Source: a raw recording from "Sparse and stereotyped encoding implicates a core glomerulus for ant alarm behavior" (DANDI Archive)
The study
The authors image odour-evoked calcium responses in the antennal lobe, the brain's first smell centre, of living clonal raider ants (Ooceraea biroi), and ask how alarm pheromones are represented across glomeruli and how alike this is between individuals.

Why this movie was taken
It is one of many recordings, each of one odour (alarm pheromone, general odorant or paraffin oil control) in one ant; it was not chosen for what it shows and may be uneventful. A worker 91-98 days into adulthood expresses GCaMP6s in olfactory sensory neurons (ObirOrco-QF2, 15xQUAS-GCaMP6s; also ie1-DsRed); brighter means more calcium. The alarm pheromone 4-methyl-3-hexanol (3%) is given from 2.3 to 7.3 s. Two-photon imaging of the right lobe; up is lateral, right is anterior, though the picture may be rotated or mirrored. Left: fluorescence, dim planes brightened. Right: rise over the first two volumes, black 0% or less to white +246%; falls are not shown, and movement or depth drift can cause speckle, patches or bright edges. Maximum projection of 8 of 33 planes (35-140 µm deep), so depth is lost; sideways shifts corrected, bleaching not. 40 frames, about 1.2 s apart, 0-47.18 s; 0.385 µm per pixel.

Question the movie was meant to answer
Does calcium in the antennal lobe change around the odour, and if so where, when and for how long?

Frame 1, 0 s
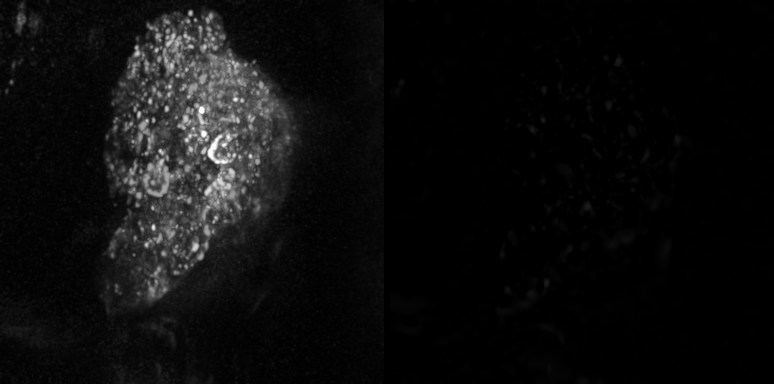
The antennal lobe is at rest here, about two seconds before the pheromone arrives. Olfactory sensory neurons in the antenna send their axons into it, and in insects axons of neurons sharing an odorant receptor generally converge on the same glomerulus, where they synapse onto projection neurons and local interneurons. Those partners are unlabelled: the Orco promoter puts GCaMP6s in the sensory neurons, so the signal here is mainly calcium in their incoming axons and terminals. When an odour binds its receptor, the receptor–Orco channel depolarises the neuron, spikes travel to the lobe, and calcium enters the terminals. The experiment asks which glomeruli 4-methyl-3-hexanol recruits, and for how long.

Resting fluorescence already outlines the lobe, because GCaMP6s glows somewhat at basal calcium. The dense small puncta are probably clustered axon terminals and varicosities, and the two bright curved profiles may be terminals lining the rim of a glomerulus. Their brightness reflects expression and axon density as well as calcium, so it does not mean those neurons are firing. The change map is almost black, with only faint scattered specks that fit noise or slight movement; since this volume helps define the baseline, that darkness cannot rule out steady spontaneous activity.

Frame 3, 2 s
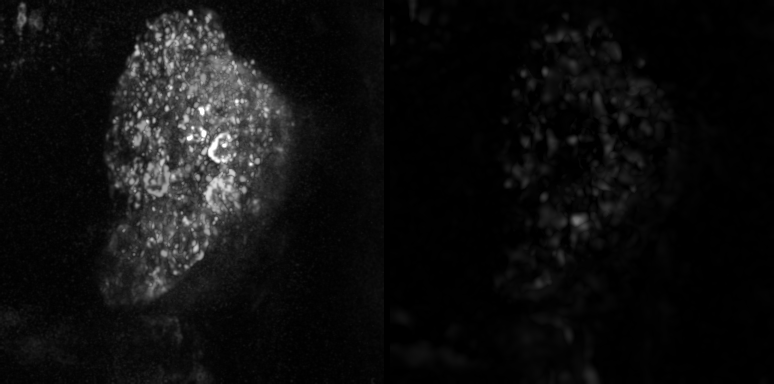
The lobe has probably shifted slightly in depth as the pheromone begins to arrive, and a clear odour response is not yet established. Through about 1 s the terminals stayed at baseline. In this volume, taken around odour onset, faint patches of apparent calcium rise are scattered across nearly the whole lobe, with one stronger spot where the main body narrows toward its lower lobe.

The terminals have also changed their apparent arrangement: the cluster beside the brightest curved profile now looks like a fuller, rounded rosette, and neighbouring puncta are redistributed. Tissue outside the lobe changes too. Calcium entering fixed axons should brighten them in place, so a small brain movement bringing different terminals into the imaged planes explains most of this better. Muscle contraction or haemolymph pumping could cause it, but neither is visible. The stronger spot could be an early glomerular response; persistence or growth during the odour would support that.

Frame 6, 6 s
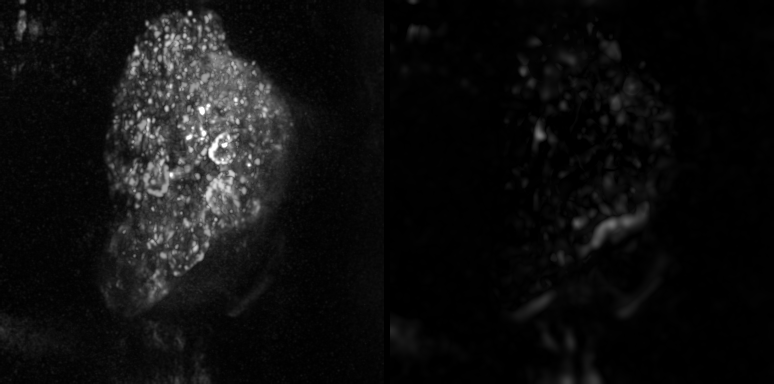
The lobe is moving more than it is responding: nearly four seconds into the pheromone, no glomerulus shows a steady calcium rise. The spot at the narrowing weakened by 4 s, returned at 5 s and faded again at 6 s, while a spot on the opposite flank did the reverse. Terminals driven by continuous odour would more likely brighten and stay bright, since GCaMP6s decays slowly; this alternation better fits tissue rocking between two depths, so the early response I suggested at the narrowing now looks less likely.

From 5 s a new band grows along the lobe's margin beside that narrowing, and by 6 s similar streaks line the lower lobe's edge and tissue outside the lobe. A rise that follows borders and extends beyond the terminals suggests that the brain or its sheath has shifted or deformed, perhaps through muscle or haemolymph pressure. A small glomerular response could still be hidden beneath this movement.

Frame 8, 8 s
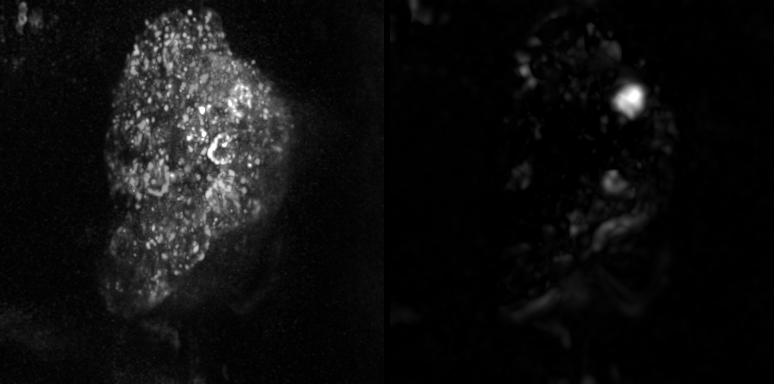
One glomerulus now responds strongly: calcium rises in a compact, glomerulus-sized patch in the lobe's broad body, between the brightest curved profile and the nearby flank. The rise appears at 7 s and nears the top of the map's range by 8 s, while a cluster of terminals brightens in the fluorescence at the same place. Movement explains this poorly, because the patch grew at 7 s just as the speckle and marginal band weakened.

The likely cause is that sensory neurons sharing a receptor are firing together and calcium is entering their terminals. The rosette beside the curved profile also rises, more weakly, and may be a second responding glomerulus, though its apparent arrangement changed with depth earlier.

The response starts over four seconds after nominal odour onset and is still growing just after offset. Slow odour delivery to the antenna could explain that lag, as GCaMP6s kinetics alone probably cannot; an offset response is less likely, since the rise began by 7 s.

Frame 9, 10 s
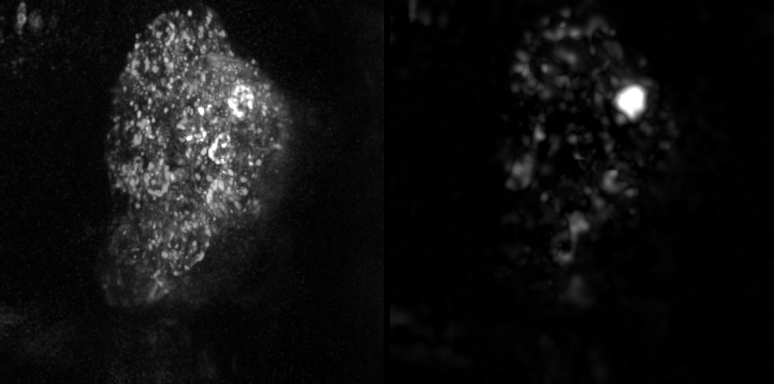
The responding glomerulus is still gaining calcium more than two seconds after nominal odour offset. Its rise now fills the compact patch solidly at the top of the map's range, so the true peak may be higher than shown. In the fluorescence its terminals stand out as a ring around a darker core. In honeybees, sensory axons end mainly in the outer rim of a glomerulus, and a similar layout here would explain the ring.

Slow indicator decay alone would give a fading signal. Growth after offset suggests that the sensory neurons are still firing, probably because pheromone arrived late or lingers at the antenna, with GCaMP6s lagging further behind.

The response has not spread into neighbouring glomeruli. The rosette keeps its weak rise but does not strengthen, leaving its status uncertain. Faint speckle has returned across the lobe while the marginal band has faded, which fits another small depth shift better than broad recruitment.

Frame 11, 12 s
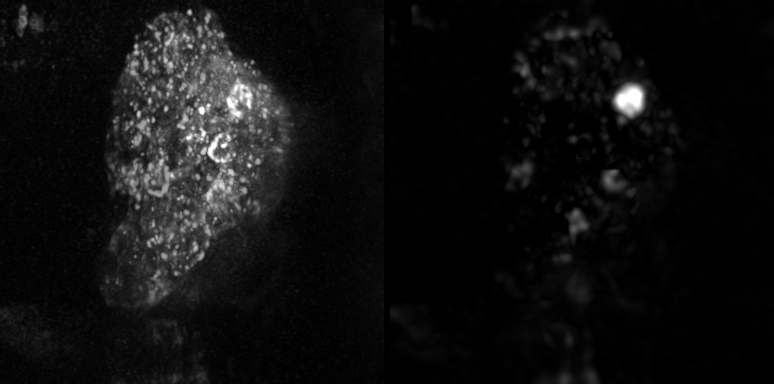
Calcium in the responding glomerulus has probably passed its peak and begun to fall, about five seconds after nominal odour offset. Its rise stays at the top of the map's range through 11 s, then by 12 s drops below it along one side, and the terminal ring dims slightly. Calcium is probably being pumped out of the terminals faster than it enters as the sensory neurons' firing wanes, with GCaMP6s decay slowing the visible fall. The unevenness could mean terminals recover at different rates, but a depth shift could also cause it: speckle fades across the lobe at 12 s while tissue beyond it brightens.

No other glomerulus answers as strongly, but the rosette is gaining support as a second, weaker responder. It stepped up at 8 s together with the main glomerulus, to roughly 65% above baseline, and it holds that level at 12 s as a compact curved rise while the surrounding speckle fades. Its straight upper edge, present since 8 s, is probably an image-alignment effect and says nothing about its calcium. The opposite flank and the narrowing are less convincing, because both fall with the speckle and the narrowing was already flickering before the response began.

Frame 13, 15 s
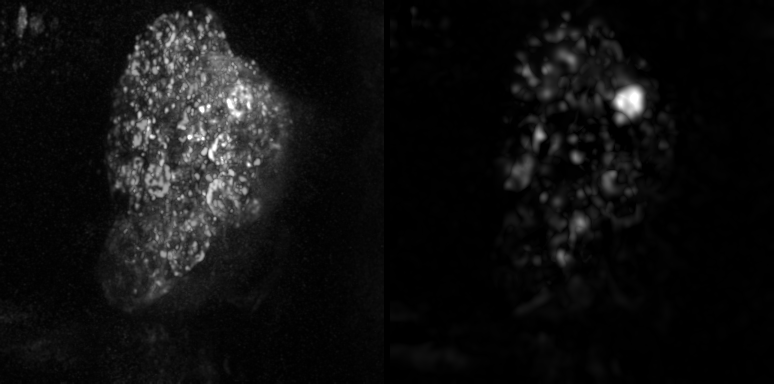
The responding glomerulus is slowly recovering, but eight seconds after nominal odour offset its terminals still hold far more calcium than at baseline. Its rise slips further below the top of the map's range at 13 and 15 s, with a dimmer centre and patchy bright lobes, and its terminal ring dims in the fluorescence. This fall from one volume to the next supports a peak before 12 s. A decline this slow probably outlasts GCaMP6s unbinding alone. The sensory neurons may still be firing weakly to lingering pheromone, or the terminals may clear calcium slowly; in fly sensory terminals, strong odour leaves calcium high well after the electrical response has ended [PMC4994068].

A small spot touching this glomerulus strengthens, and another grows near the lobe's centre. At 15 s, though, speckle strengthens across the whole lobe, while clusters on the opposite flank and around the curved profile change their apparent arrangement. Another depth shift explains these together better than late recruitment of new glomeruli, and it may also exaggerate or mask part of the main glomerulus's fall. The rosette holds the level it reached at 8 s. A weak response that began then would not be expected to grow now, so it remains a candidate second glomerulus.

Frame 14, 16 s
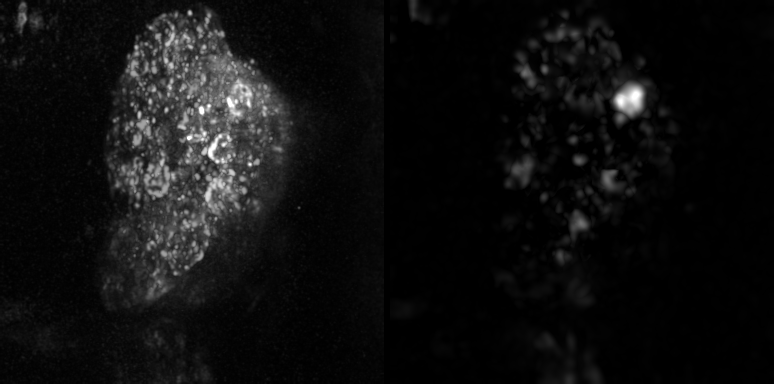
The responding glomerulus still holds high calcium almost nine seconds after nominal odour offset, and its recovery is slow and uneven. Its rise keeps the same footprint but now separates into two bright lobes with a dimmer cleft between them. The lobes may be clusters of terminals that carry more indicator or clear calcium more slowly, though a depth change could reshape the patch in the same way.

The brain has indeed moved again: the speckle that spread across the antennal lobe at 15 s weakens, the upper spot on the opposite flank nearly vanishes, and tissue beyond the lower lobe brightens in both views. This supports reading the 15 s speckle as movement rather than late recruitment. The spot touching the main glomerulus dims too, so it gains no support as a separate response, and the central spot loses over a third of its rise. The rosette does not share this drop, which fits calcium in its terminals better than movement. The lower flank and narrowing weaken a little, leaving a lasting depth offset the likelier cause there.

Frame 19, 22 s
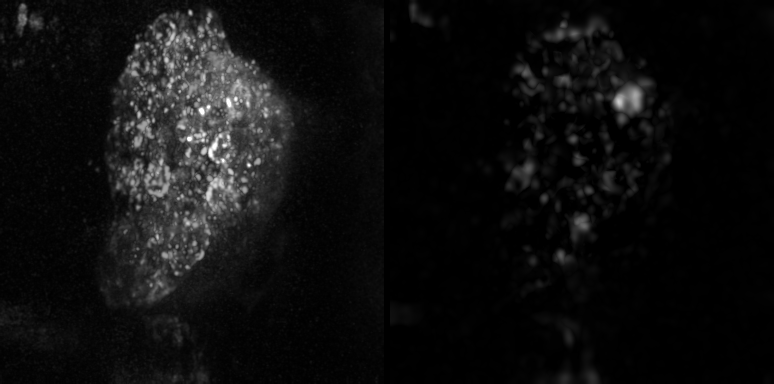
The responding glomerulus is clearing its calcium, but almost fifteen seconds after nominal odour offset its terminals still hold well above baseline. Its rise shrinks in strength rather than area, from near the top of the map's range at 16 s to mid-range at 22 s, and the terminal ring loses its outline in the fluorescence. The fall is already visible by 18 s, before the lobe moves again, so depth alone does not explain it. Sensory input is probably waning as pheromone clears from the antenna, while terminals pump calcium out. The larger of the two bright lobes fades faster, and from about 18 s the smaller one is the brighter. This could mean terminals recover unevenly.

At 19 s the brain shifts: speckle spreads across the antennal lobe and stays through 22 s, while the curved profile changes shape. The central spot breaks up at that moment, which weakens its case as a sustained response. No new glomerulus is recruited. The rosette declines alongside the main glomerulus, by roughly a third since 16 s, even as the speckle comes and goes. That shared time course strengthens the case for a second, weaker response there.

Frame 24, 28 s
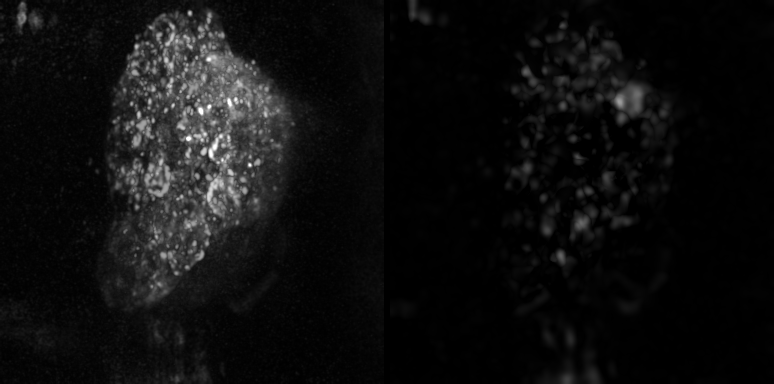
The responding glomerulus keeps clearing calcium, but so slowly that about twenty-one seconds after nominal odour offset its terminals are still clearly above baseline. Its rise holds nearly steady to 23 s, then slips to a weak-to-middling level by 28 s within much the same footprint. The larger bright lobe fades more than the smaller one beside it, so neighbouring terminals may recover at different rates. Such a long tail probably reflects weak firing to residual pheromone or slow calcium extrusion; these data cannot separate the two.

The brain is still rocking: speckle thins by 24 s and returns in a different pattern at 25 s, while tissue beyond the lower lobe vanishes and reappears and streaks come up along the lobe's margin. The rises at the narrowing and opposite flank waver with these shifts, as movement would predict. The spot touching the main glomerulus does not share its steady decline, so it gains no support as part of the response.

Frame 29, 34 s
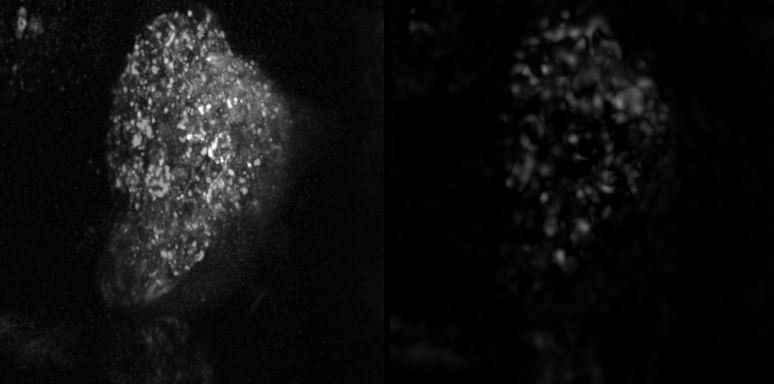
The responding glomerulus is still clearing calcium, and about a quarter of its peak rise remains almost twenty-seven seconds after nominal odour offset. At 30 s speckle almost disappears across the antennal lobe while the glomerulus stays distinct, which is good evidence that its lingering signal is calcium in the terminals rather than movement. By 33 and 34 s it averages about 60% above baseline, roughly twice the level of the tissue around it, and its edge merges with the surrounding patches. The smaller bright lobe keeps the lead it took at about 18 s and now stands well above the larger one. Sensory firing has probably weakened greatly, leaving slow extrusion to remove the rest. Bleaching is uncorrected, but with about 8% of resting fluorescence lost so far it can account for only a small part of the fall.

Patches jump up at 31 s, strongest in the upper lobe, just as terminals there and in the rosette change their apparent arrangement. That abrupt, scattered onset fits another depth shift better than late recruitment. A faint haze beside the responding glomerulus from 30 s is too weak to count as a neighbour responding.

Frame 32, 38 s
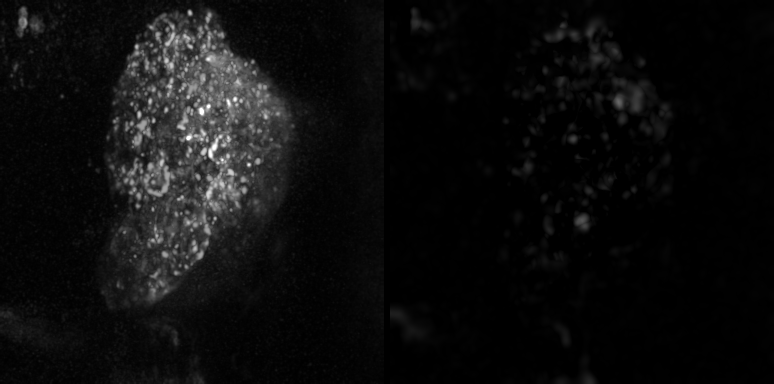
The responding glomerulus still holds calcium about thirty seconds after nominal odour offset, and it keeps clearing it at much the same proportional pace. Its average rise falls from about 60% at 34 s to about 40% at 38 s, in keeping with a signal that has roughly halved every ten seconds since 15 s. It stands out again because the patches around it fade even more. The smaller of its two bright lobes remains clearly the stronger. So steady a decline suggests that one slow process sets the pace, probably calcium extrusion from the terminals or the gradual loss of residual pheromone, while the sensory neurons approach resting firing.

The brain is settling back toward its baseline depth: upper-lobe patches fade, and terminals beside the brightest curved profile lose the arrangement they had at 34 s. This supports reading the 31 s jump as movement. A spot at the narrowing holds while its surroundings fade, so movement explains it less completely than I suggested. Without a clear odour-locked rise, it could be spontaneous activity, a weak response or a lasting local offset.

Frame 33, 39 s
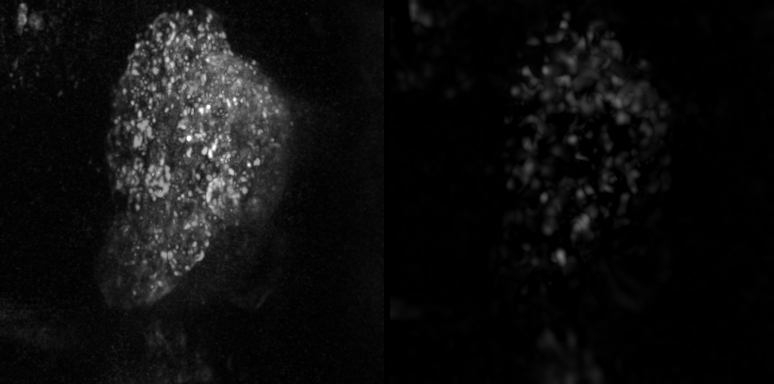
The brain has shifted in depth again, and this blurs the last of the odour response rather than adding a new one. Within one volume, weak rises return across almost the whole antennal lobe, densest in its upper part. Terminals around the brightest curved profile again look like a fuller rosette, a second rosette-like cluster stands out on the opposite flank, and tissue beyond the lower lobe brightens in both views. Sensory neurons of so many receptor types are unlikely to fire together about thirty-two seconds after odour offset, so the settling I described at 38 s was only a pause.

The responding glomerulus has lost its compact outline: its larger lobe breaks into faint patches and its smaller one is no brighter than nearby spots. Its average rise, though, is unchanged from 38 s at about 40%, still roughly twice that of the tissue around it. Some calcium probably remains in its terminals, but movement now adds too much for the amount to be trusted. The spot at the narrowing persists but changes shape. A brighter spot reappears below it in the lower lobe, one that has come and gone with the speckle throughout, so movement is the likeliest cause there.

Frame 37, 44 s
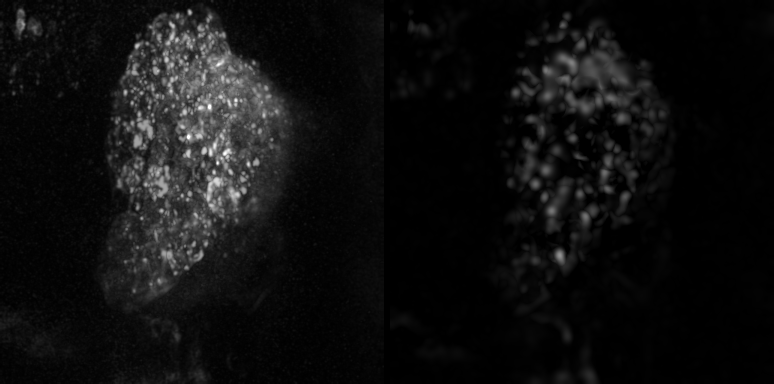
The antennal lobe is still being moved, and no glomerulus shows a clear new response; the one that answered the pheromone has no compact rise left to separate from its surroundings. Its terminals are probably near baseline calcium, though the shifting tissue prevents proof of full recovery.

In the upper lobe a smooth, broad rise emerges by 42 s and strengthens at 44 s to roughly 55% above baseline, more coherent than the usual speckle. Spontaneous firing or late activity could raise terminal calcium there. A depth shift is likelier, because neighbouring upper-lobe patches strengthen with it and scattered spots strengthen across the lobe at 44 s, although this particular area barely changed when its neighbours jumped at 31 s. Tissue beyond the lower lobe fades by 41 s and returns at 44 s as thin strands, while a streak beside the lobe appears strongly at 41 s and then weakens, so the brain or its sheath is still deforming.

The spot at the narrowing keeps its form through 42 s, then stretches and shifts at 44 s as the lobe moves, which again points to movement. The brighter spot below it in the lower lobe stays, its cause unclear.

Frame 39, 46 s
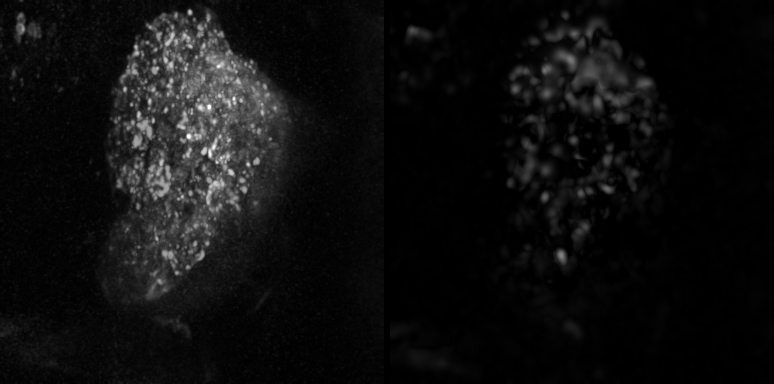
The responding glomerulus has lost its odour signal, and the antennal lobe ends the recording still moving rather than answering anew. Two spots toward the opposite flank brighten at 45 s and dim by 46 s, while the rosette loses its full, rounded form and the strands beyond the lower lobe nearly vanish. The spot at the narrowing also peaks at 45 s and dims to little more than half by 46 s. Terminals changing appearance together with tissue outside the lobe point to another depth shift.

The broad upper-lobe rise survives as speckle thins lower down, so simple whole-lobe rocking explains it less completely than I suggested. A lasting local tilt or deformation is still likeliest, though slow spontaneous activity remains possible.

Overall, one glomerulus gives the only strong response: its terminal calcium rises from 7 s, peaks around 10–11 s at well over 200% above baseline and then roughly halves every ten seconds, with about 40% left at 38 s. The rosette probably adds a second, much weaker response that steps up at 8 s and fades over the next fifteen seconds or so. Movement could conceal others, so this does not establish how many receptor types detect the pheromone.

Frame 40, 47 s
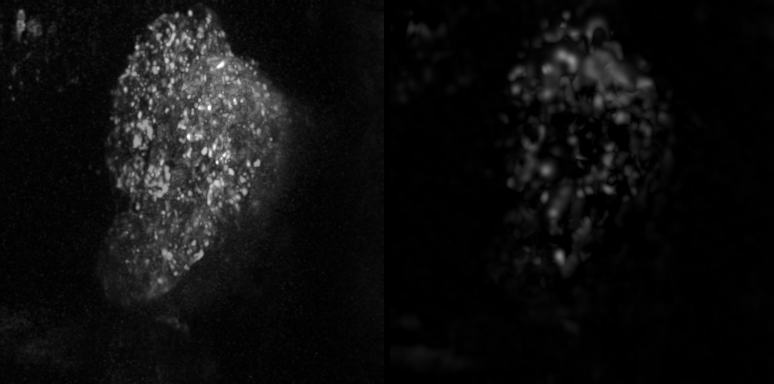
The antennal lobe ends the recording without a new odour response, and the responding glomerulus regains no compact rise forty seconds after nominal odour offset. Its sensory neurons have probably returned to resting activity, although falls below baseline are not shown and bleaching, about 11% of resting fluorescence by now, is uncorrected, so full recovery remains unproven.

The broad upper-lobe rise strengthens slightly and keeps its outline. A bright elongated profile also stands out within it in the fluorescence but leaves only a faint streak in the change map. Terminals reappearing as the tissue tilts explain this better than a shared burst of calcium, though slow spontaneous activity remains possible. Nearby spots brighten, a diffuse streak strengthens toward the narrowing and other specks dim, while tissue beyond the lower lobe stays weak. This mixed pattern fits local deformation better than whole-lobe rocking. The spot at the narrowing has faded to a dim streak without ever settling into an odour-locked course, so it was more probably displaced tissue than a response. The bright spot below it in the lower lobe remains, its cause unresolved.

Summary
In the ant antennal lobe, axons of olfactory sensory neurons sharing a receptor generally converge on one glomerulus. Odour-evoked spikes admit calcium into their terminals, and GCaMP6s reports it. The terminals begin near baseline, and from about 2 s weak, scattered changes appear that brain movement explains better than firing. At 7 s, nearly five seconds after nominal onset of 4-methyl-3-hexanol, calcium rises in one compact glomerulus about 10 µm across. It nears the top of the map's range by 8 s and peaks around 10–11 s at well over 200% above baseline, when its terminals form a ring around a darker core. Calcium then roughly halves every ten seconds: to mid-range at 22 s, about 80% at 28 s, 60% at 34 s and 40% at 38–39 s, before merging with its moving surroundings by about 42–44 s. The rosette beside the brightest curved profile steps up more weakly at 8 s and fades over the next fifteen seconds, so it is probably a second responding glomerulus. Sensory firing probably wanes as pheromone clears, while terminals extrude calcium. The brain keeps shifting in depth, notably around 15, 19, 31 and 39 s, and a broad upper-lobe rise of uncertain cause lasts from 42 s to the end.

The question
Yes: calcium rises after the pheromone, strongly in one glomerulus in the lobe's broad body and probably weakly in a second. The main rise starts at 7 s, peaks at 10–11 s, after nominal offset at 7.3 s, and remains detectable until about 38–40 s, over 30 s in all. The frames from 7–11 s show the rise best; those at 22, 28, 30 and 38 s show the decline. The odour is very probably the cause. A second trial of the same odour in this ant lights a glomerulus at the matching place from the same 7 s, with the same decline, whereas paraffin oil alone gives no compact rise there. Two other ants given this odour also have their strongest glomerulus in a similar place, rising from 6–7 s. Sparse responses fit related work in this species, where only a small fraction of about 500 glomeruli answered two other alarm pheromones [PMC11265976]. Movement could still hide weaker responses, the map saturates at the peak and omits falls, and only 8 of 33 planes are shown. Bleaching is uncorrected, but at about 11% by the end it is too small to explain the decline.

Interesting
1. The response starts almost five seconds late and outlasts the odour by about 30 s. The late start recurs across trials and ants, and related work from this preparation takes its baseline from the first five volumes because responses typically come later [PMC11265976], so slow odour delivery is the likely cause. The tail's half-time of about ten seconds also recurs in this ant's second trial. Residual pheromone, continued firing or slow clearance could set it; in flies, terminal calcium after strong odour outlasts the electrical response [PMC4994068]. I am confident of the timing, not of the tail's cause. Measuring odour at the antenna while recording spikes would separate these.

2. The rosette probably gives a second, weaker response of about 60%. It rises with the main glomerulus, decays with it and follows lobe movement only weakly; the matching site rises again in the second trial. Confidence is moderate, because the oil trial shows a smaller, earlier rise there, from about 4 s with no step at 8 s. The spot at the narrowing, by contrast, rises and falls with movement and is probably not a response. More oil and odour trials with a calcium-insensitive marker would decide both.

3. The main glomerulus shows a terminal ring at its peak, then two lobes, the smaller being the brighter from about 18 s. The ring fits sensory endings concentrated in the glomerular rim, as in most honeybee glomeruli [PMC3807565]. Confidence is moderate for the ring and low for unequal recovery, because the smaller lobe still reads about 60% at the end, when movement dominates. Single-plane imaging with a structural marker would test both.

4. The upper lobe gains a broad rise from 42 s, near the main glomerulus. Neither the second odour trial nor the oil trial shows a comparable rise at the matching site, so it is not a reliable part of the response. Local tilt is likelier than slow spontaneous activity, and confidence in a biological cause is low.

